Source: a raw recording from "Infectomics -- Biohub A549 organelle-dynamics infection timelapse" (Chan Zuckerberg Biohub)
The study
A collection of live A549 human lung adenocarcinoma cells carrying fluorescent reporters, imaged in 3D over time on Mantis, a combined label-free and light-sheet microscope, to follow organelle dynamics with and without virus. With this marker, 30 fields in five wells received Zika virus at MOI 5; 6 fields in one well were uninfected controls (no virus or vehicle).

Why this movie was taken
It is one of the Zika virus fields, not chosen for what it shows. Left panel, fluorescence: green is G3BP1, a cytosolic protein that gathers in stress granules; magenta is pAL17, a viral infection reporter. The record does not explain pAL17; from general knowledge, flavivirus sensors of this kind are anchored in the endoplasmic reticulum and move into the nucleus once cut by the viral protease. Right panel: label-free phase of the same field, one plane. 55 frames, 30 min apart, nominally 3 to 30 h after infection; 0.227 µm per pixel. Fluorescence is a projection that may not span the whole cell depth, shown with gamma 0.7 and fixed contrast; the brightest parts can saturate. Bleaching, drift and focus are uncorrected.

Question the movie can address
Do the distributions of G3BP1 and the infection reporter, and the cells' shape and number, change over time in a field given Zika virus, and if so when and in which cells?

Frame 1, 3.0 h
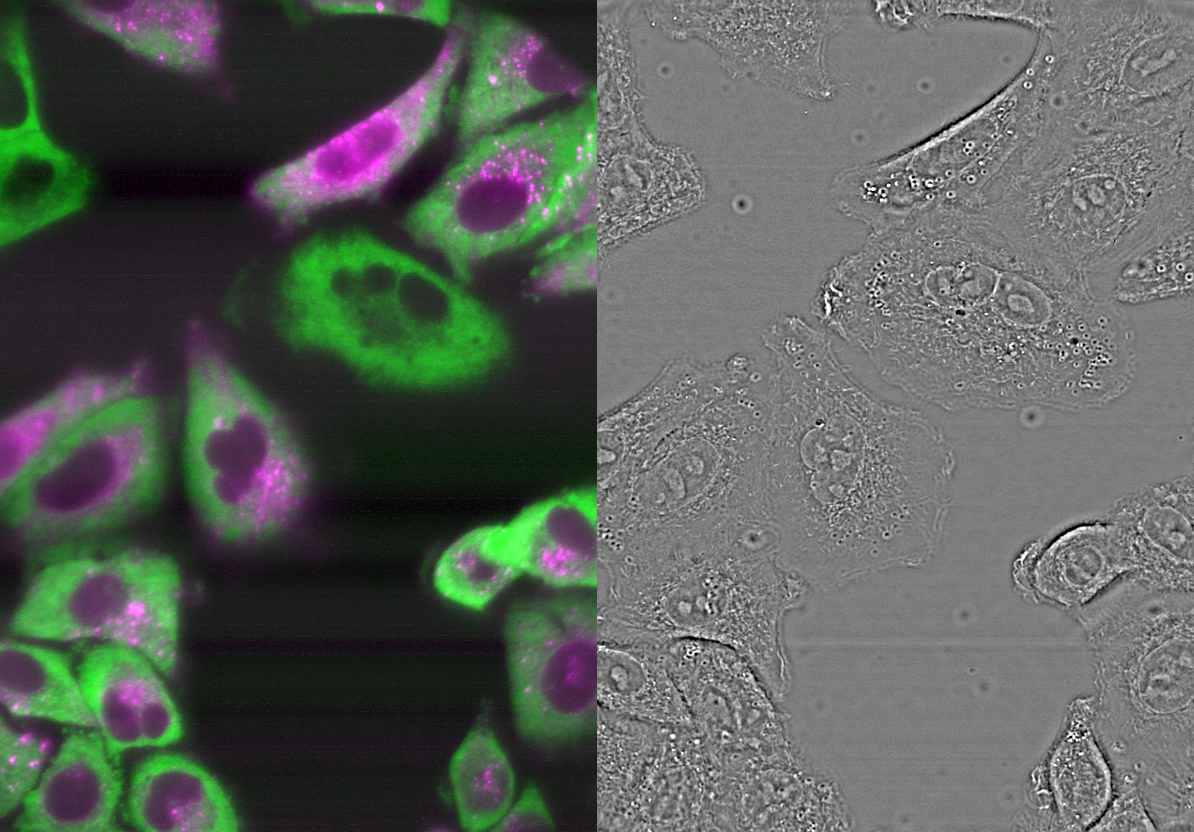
These A549 lung epithelial cells are being followed early in Zika infection, when flaviviruses have typically entered by endocytosis and begun translating their RNA at the ER, but have made little protein. G3BP1 is an RNA-binding protein that normally stays dispersed in the cytosol. When translation initiation stalls, for example after PKR senses double-stranded RNA, it condenses with untranslated mRNA into stress granules; in other work, Zika often blunts this response. pAL17 probably reports viral protease activity by moving from ER membranes into the nucleus when cut. The experiment therefore asks whether cells show infection, stress or death, and in what order.

For now the cells look unstressed: G3BP1 fills the cytoplasm smoothly, is excluded from nuclei and forms no evident granules. The cells are spread and attached, with intact nuclei, clear nucleoli and thin lamellae; round vesicles or lipid droplets crowd some of them. pAL17 varies widely, mostly as juxtanuclear puncta, perhaps reporter in Golgi or lysosomes, over a faint nuclear signal. One elongated cell already has strong nuclear and perinuclear signal, while a large cell with two or more nuclei or lobes has almost none and may be unable to report infection. Since nuclear signal exists this early, it is probably partly baseline, so each cell must be judged against its own start.

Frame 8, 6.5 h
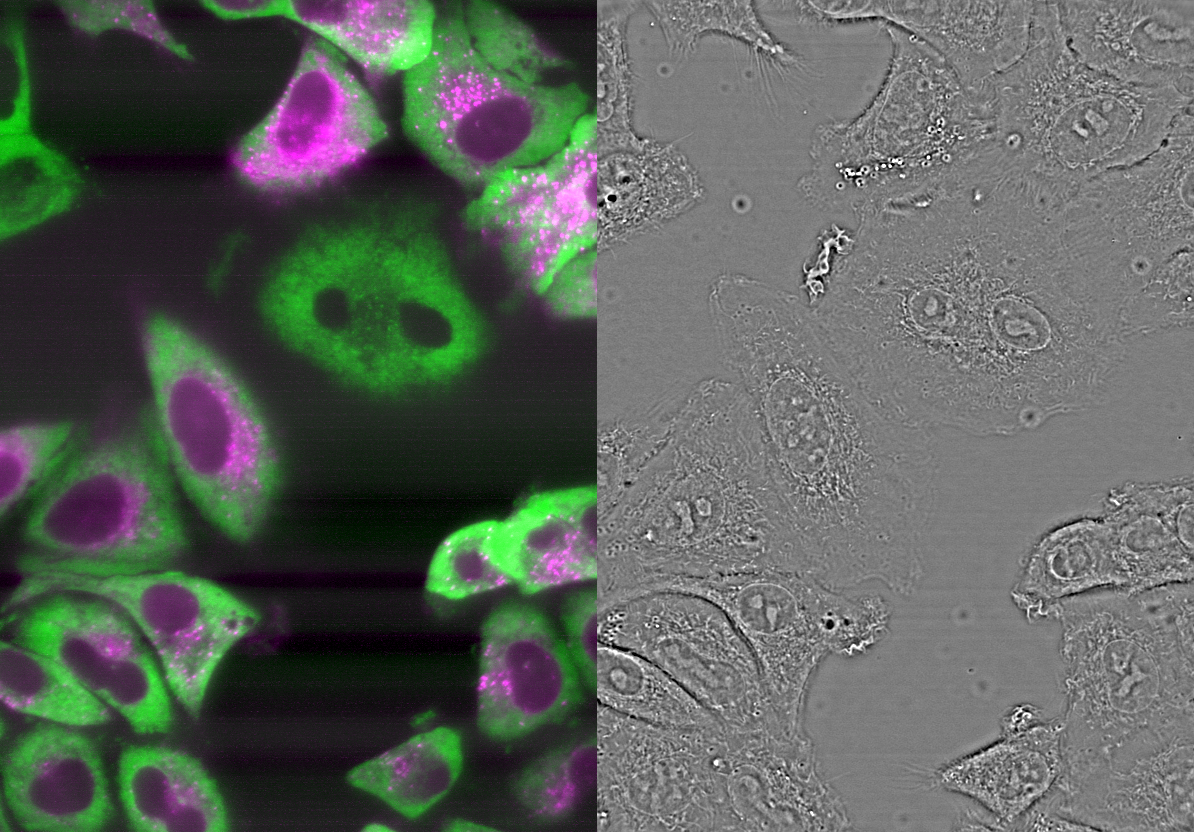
The cells are still behaving as a healthy, motile epithelial line, with no clear sign of viral protease activity. No cell clearly gains nuclear pAL17 over its own start. In the elongated, brightly labelled cell, which pulls in its long tail and becomes compact, the reporter ends up stronger around the nucleus than inside it, so its early nuclear signal was probably baseline expression. Juxtanuclear pAL17 puncta persist in its neighbours, consistent with ordinary reporter trafficking or turnover.

The large cell now resolves as binucleate: its lobed nucleus rounds up, its peripheral vesicles largely clear, and ruffles appear at different parts of its margin. Very fine G3BP1 specks emerge between its nuclei by 6.5 h. They are too small and faint to call stress granules, and could be cytosol mottled by crowded organelles. Elsewhere G3BP1 stays diffuse.

Near the right edge a cell is rounded on retraction fibres at 4.0 h, with pAL17 gathered in a few puncta, and by 4.5 h two flat cells abut in its place. It has very probably divided, though the moment of cleavage fell between frames.

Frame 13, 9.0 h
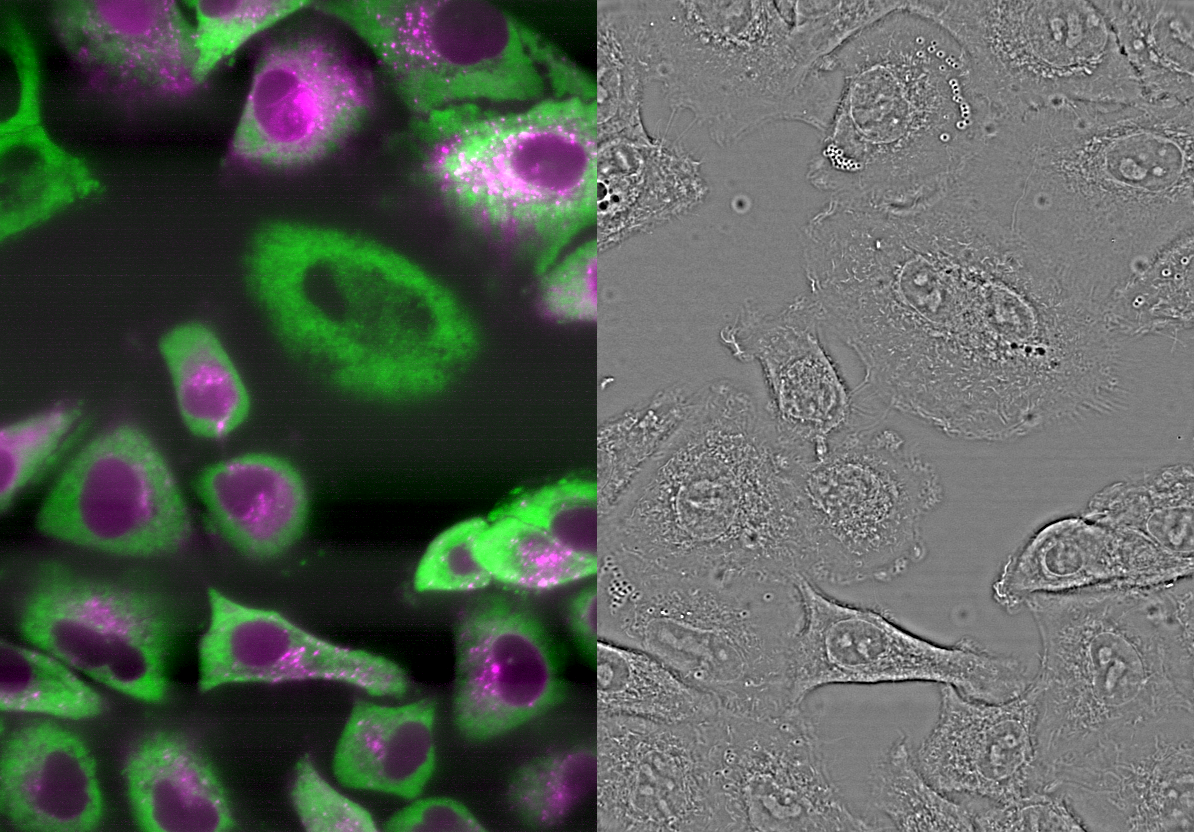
The field is still growing and migrating, with no evident block from infection. The spindle-shaped cell beside the binucleate one, flat with an intact nucleus at 8.0 h, is in metaphase by 8.5 h: it has rounded up on retraction fibres, with chromosomes aligned in a plate. By 9.0 h two daughters are respreading along its former long axis, still joined by a thin link, probably the midbody bridge.

This division also tests the reporter. At metaphase the distinct nuclear pool of pAL17 is gone, leaving puncta on both sides of the plate; nuclear signal is back in both daughters by 9.0 h. Some pAL17 is therefore probably soluble and reimported, so nuclear signal here need not mean protease cleavage.

In the brightly labelled cell, pAL17 concentrates in a patch beside and over the nucleus, more like crowded ER or Golgi than nuclear entry. The binucleate cell's G3BP1 specks fade rather than grow, arguing against stress granules. Below, another cell detaches from its neighbours and stretches into the gap.

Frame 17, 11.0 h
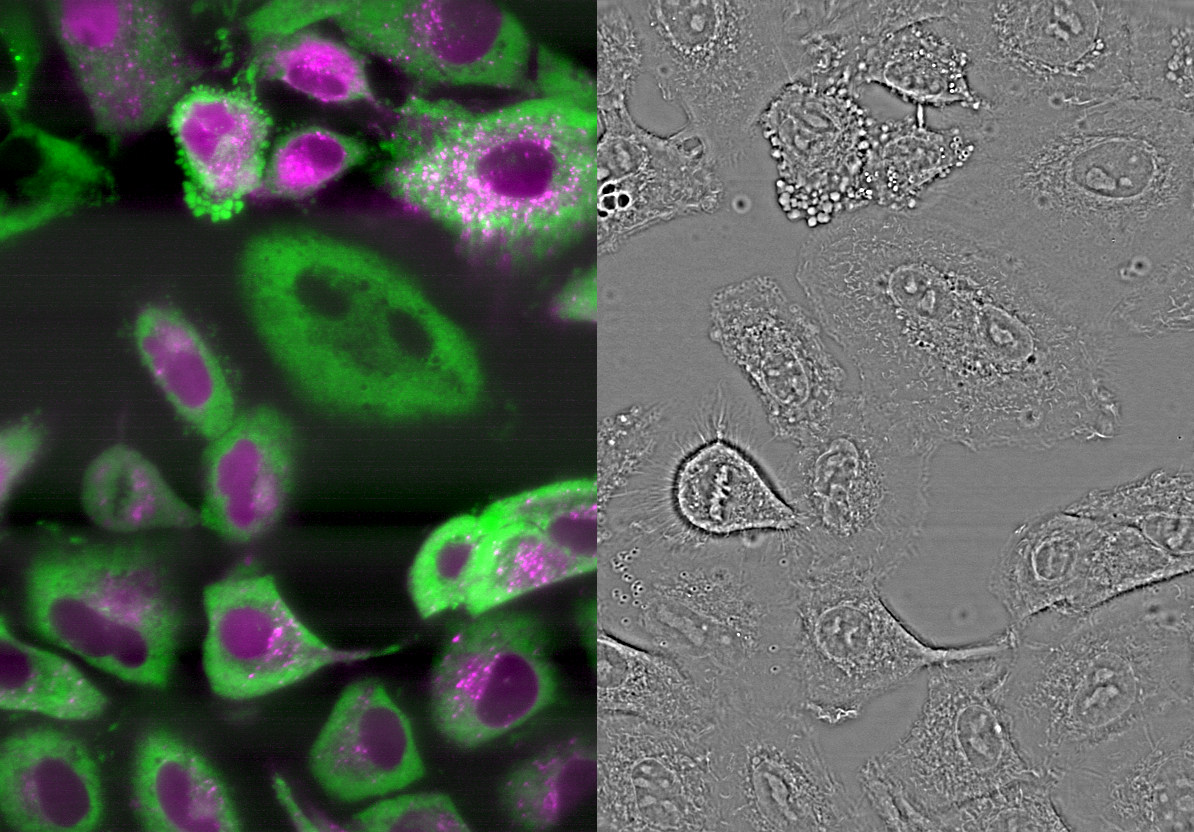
The culture is still dividing, and the brightly labelled cell shows again that nuclear pAL17 need not mean infection. Near the top, it rounds up by 10.0 h, spreading pAL17 and puncta through its cytoplasm, and cleaves at 10.5 h; by 11.0 h both respreading daughters have bright nuclei again. The triangular cell loses its distinct nuclear pool at 10.5 h, probably as its envelope breaks down, and reaches metaphase at 11.0 h.

Elsewhere pAL17 may be giving its first infection signal. In the lower daughter born at 9.0 h, the nucleus goes from about 1.5 to 2.7 times the surrounding cytoplasm by 11.0 h, and in the non-dividing tapered cell from parity to 1.6 times. Reimport after mitosis cannot explain the tapered cell, so early protease cleavage is possible there.

A neighbour arriving from the top contracts and blebs from 10.0 h. G3BP1 fills the blebs, and its nucleus is not evidently fragmented, so amoeboid-like movement, stress or early death all remain possible.

The binucleate cell's G3BP1 stays smooth. A marginal ruffle precedes a G3BP1-excluding vacuole at 10.5 h, probably a macropinosome. A few bright G3BP1 dots in a cell at the upper left edge deserve watching.

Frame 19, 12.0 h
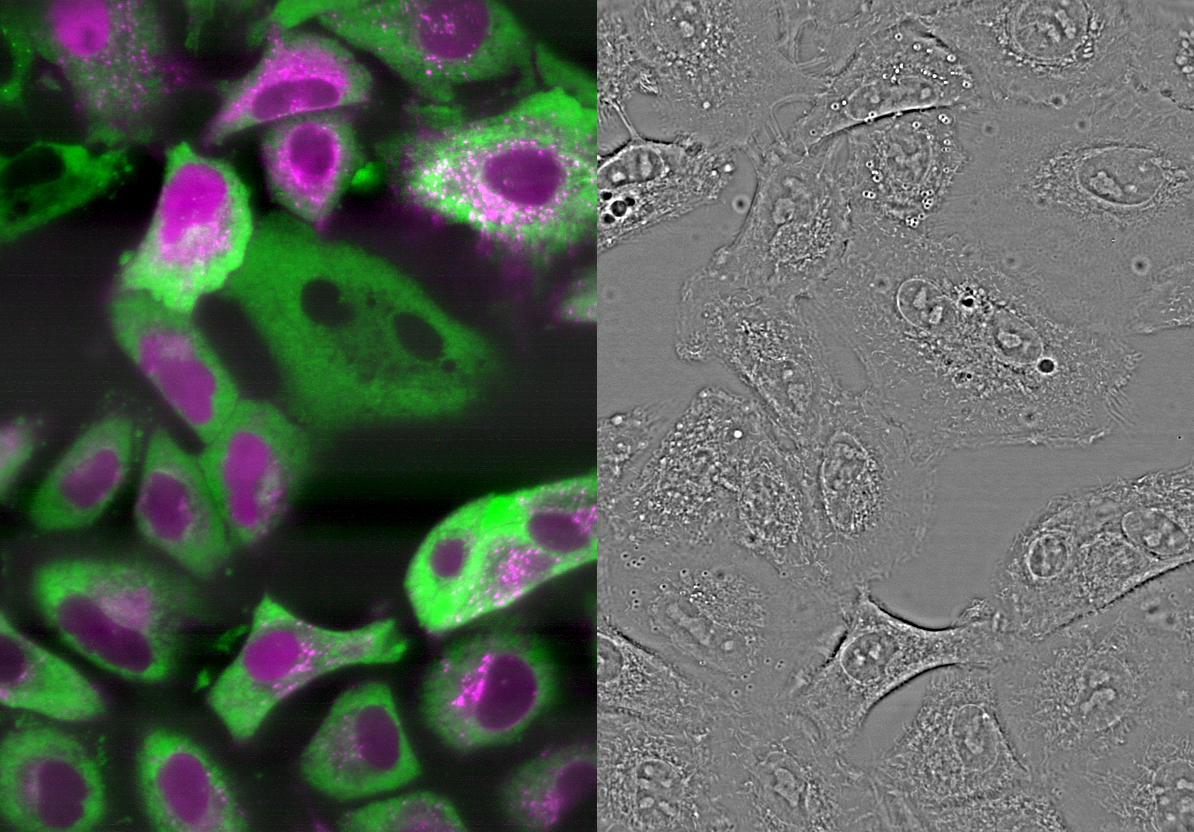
Two kinds of cell are separating by what pAL17 does after it returns to the nucleus. In the lower of the earlier top pair of daughters, the nucleus falls from 1.8 to about 1.2 times the surrounding cytoplasm between 11.0 and 12.0 h, as the reporter returns to a perinuclear rim and puncta; spreading and a return to ER and other membranes explain this. In the pair beside the binucleate cell the opposite happens: the lower daughter's nucleus reaches about 4 times its cytoplasm by 12.0 h, and its sister's nearly 3 times. The tapered cell, which has not divided, reaches 2. A one-way shift out of the cytoplasm is what protease cleavage should produce, so these cells are probably infected.

The blebbing cell recovers, which makes early death unlikely. Its blebs gather at the leading end at 11.5 h and are largely replaced by a broad, smooth, G3BP1-filled lamella by 12.0 h. Probably its actin cortex regained its hold on the membrane and adhesion resumed. Its nuclear pAL17 is strong and even, and it too is a cell to watch.

The triangular cell completes division: two ragged daughters at 11.5 h are flat by 12.0 h.

Phase-dark vacuoles now lie near the binucleate cell's nuclei, at least one excluding G3BP1, consistent with macropinosomes moving inward. No stress granules are evident there.

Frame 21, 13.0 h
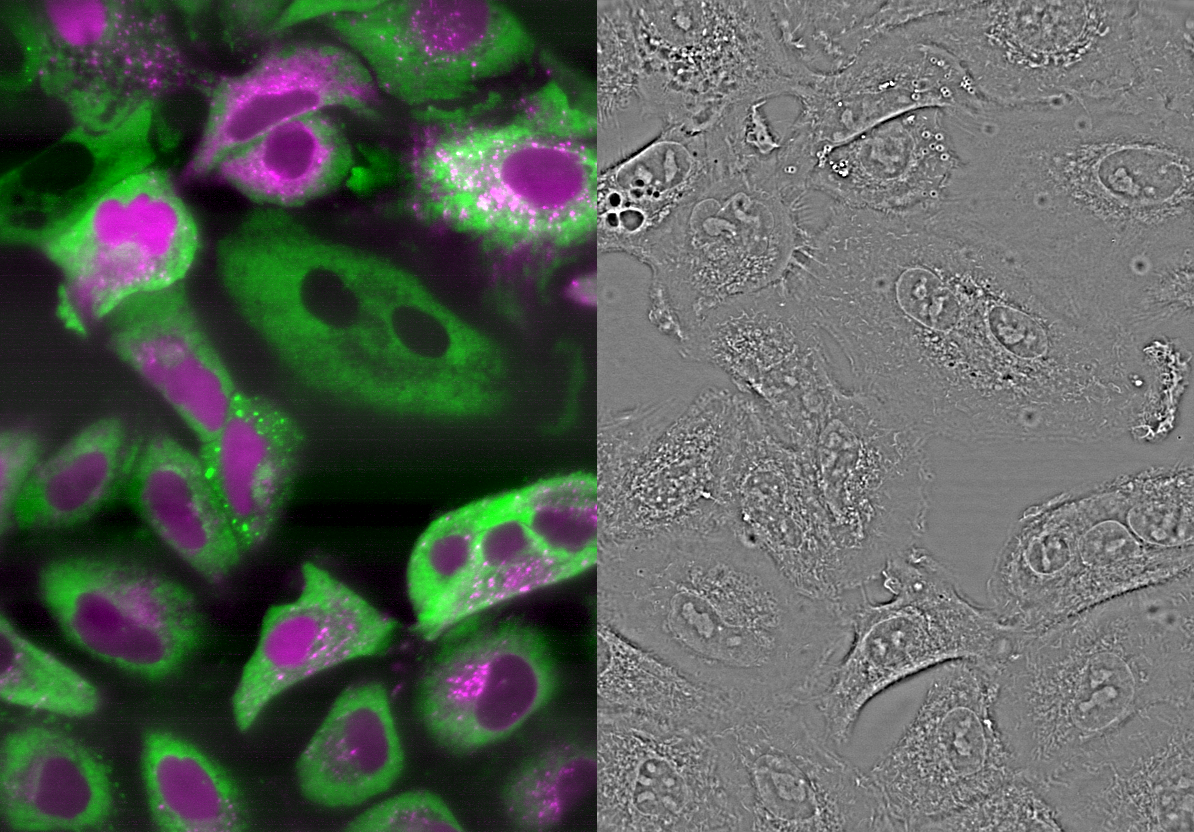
The first cell with widespread stress granules assembles them after its reporter has already moved. The lower daughter below and beside the binucleate cell has smooth cytosolic G3BP1 at 12.5 h and many bright cytoplasmic foci of different sizes by 13.0 h, with dimmer cytosol between them. G3BP1 has therefore probably condensed with mRNA released from stalled ribosomes. Its nuclear pAL17 has been about 4 times the surrounding cytoplasm since 12.0 h, against less than parity in its parent before division. Protease activity thus probably came first, and viral double-stranded RNA activating PKR is a good candidate trigger, though other stresses could do the same.

Cleavage alone does not dictate the timing: its touching sister and the tapered cell, with nuclei more than twice as bright as their cytoplasm, keep diffuse G3BP1. The granule-free large cell at the lower right keeps a dark nucleus and juxtanuclear pAL17 puncta.

The formerly blebbing cell draws in its broad lamella, and its pAL17-rich nucleus, brighter than at 12.0 h, becomes deeply lobed around a juxtanuclear patch. G3BP1 stays largely diffuse there; contraction or crowded organelles may be folding the nucleus, which is not fragmenting. The binucleate cell clears its dark vacuoles and forms no granules.

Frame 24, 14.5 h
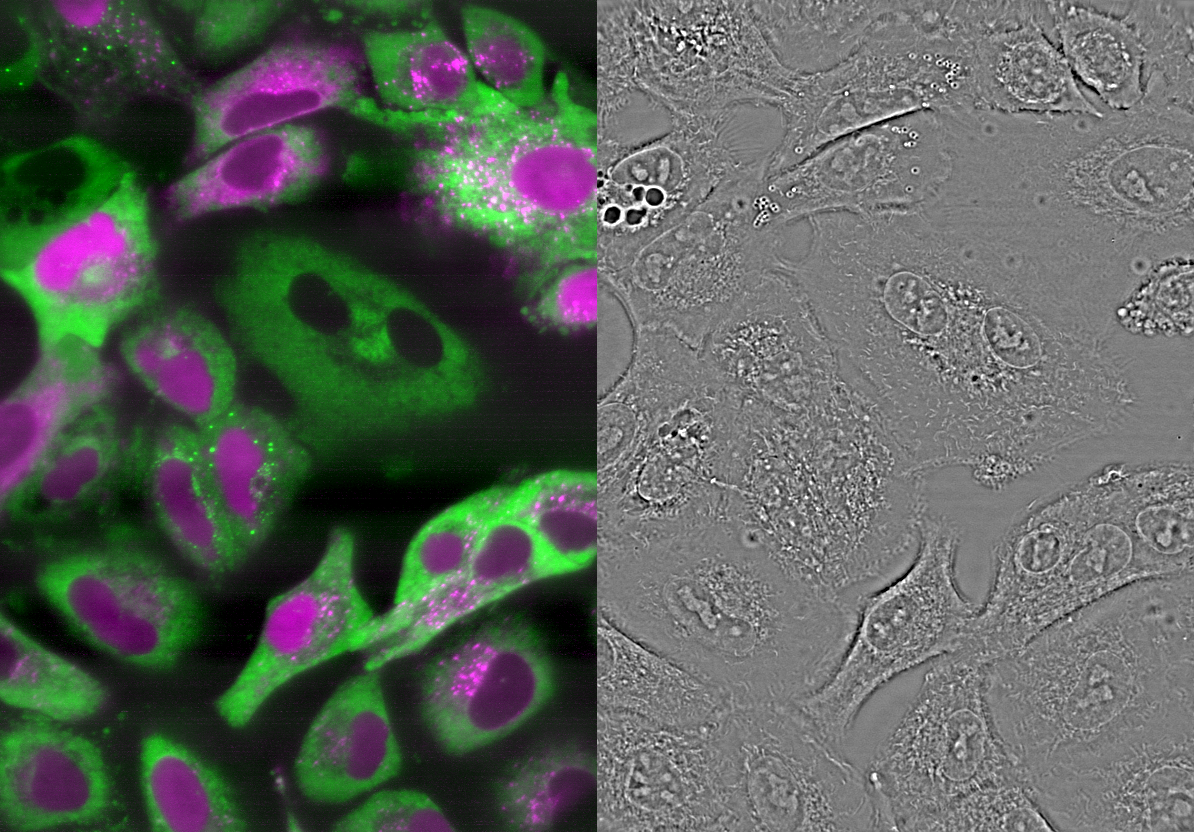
The stress response is no longer confined to one cell. The touching neighbour of the first granule-bearing cell, a daughter of the triangular cell and still largely smooth at 13.5 h, has many small G3BP1 foci by 14.0 h. In the first cell the large foci give way to smaller, scattered ones by 14.5 h, so its granules are probably partly dissolving as translation resumes or viral factors oppose assembly. Its pAL17 stays mainly nuclear; the neighbour's nucleus is only about 1.7 times its cytoplasm, so the degree of cleavage does not set the moment of granule assembly.

The reporter keeps shifting elsewhere: the tapered cell's nucleus reaches 3 times its cytoplasm while G3BP1 is still smooth, and the bright cell at the right edge doubles its ratio from 0.6 to 1.2 between 12.0 and 14.5 h.

The binucleate cell instead gathers G3BP1 into a mesh-like patch between its nuclei at 14.0 h, brighter by 14.5 h. Similar patches sit in nuclear indentations in the formerly blebbing cell and the cell beneath it. In A549 cells Zika replication vesicles cluster on one side of the nucleus, at the microtubule-organizing centre (PMC13288479), and G3BP1 binds Zika RNA (PMC6613768), so these may be infection sites; crowded organelles remain possible.

Growth continues: an upper cell rounds at 14.0 h and is two daughters by 14.5 h.

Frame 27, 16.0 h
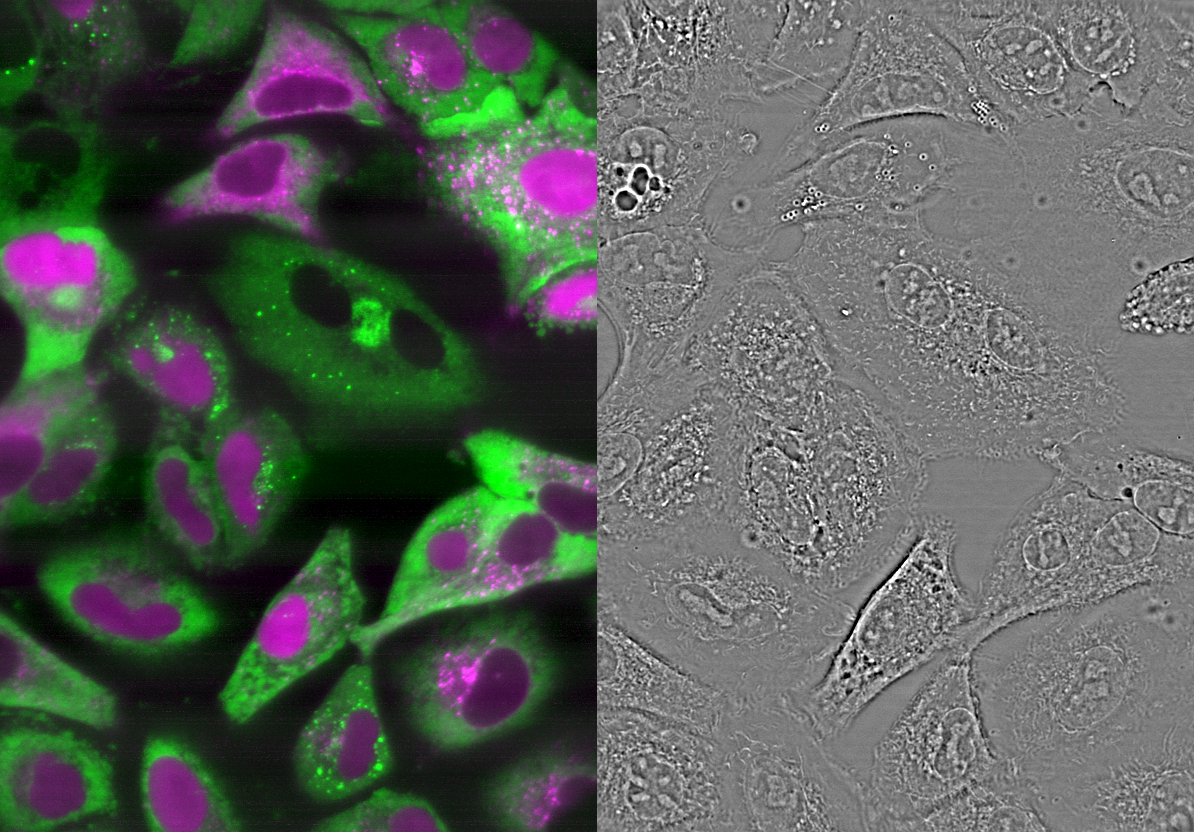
The stress response now appears in more cells, and in two of them a perinuclear G3BP1 patch comes first. In the binucleate cell the patch between the nuclei grows denser through 15.0 h while the cytosol stays smooth. Many small G3BP1 foci then appear throughout the cytoplasm at 15.5 h and persist at 16.0 h as the patch brightens further. The cell beneath the formerly blebbing one follows the same order, with granules by 15.0 h. This fits replication sites forming first and leaking double-stranded RNA that activates PKR, though the patch is not shown to be viral.

A lower cell, smooth at 14.5 h, holds large granules by 15.0 h without an evident earlier patch, so that order is not universal. The reporter's order is more consistent: this cell's nucleus had doubled, from parity with its cytoplasm at 9.0 h to about 2.2 times, before its granules formed. Foci in the first pair thin out or gather beside indented nuclei, again suggesting transient granules. Another cell's nucleus bends into a kidney shape as its own ratio passes 2.

The tapered cell, its nucleus now over 5 times its cytoplasm, fills with G3BP1-excluding vacuoles at 16.0 h, perhaps swollen endosomes or ER. The bright right-edge cell's nucleus has roughly tripled in brightness since 11.0 h. Granule-free cells with dark nuclei do not change, and the binucleate cell has too little reporter to tell.

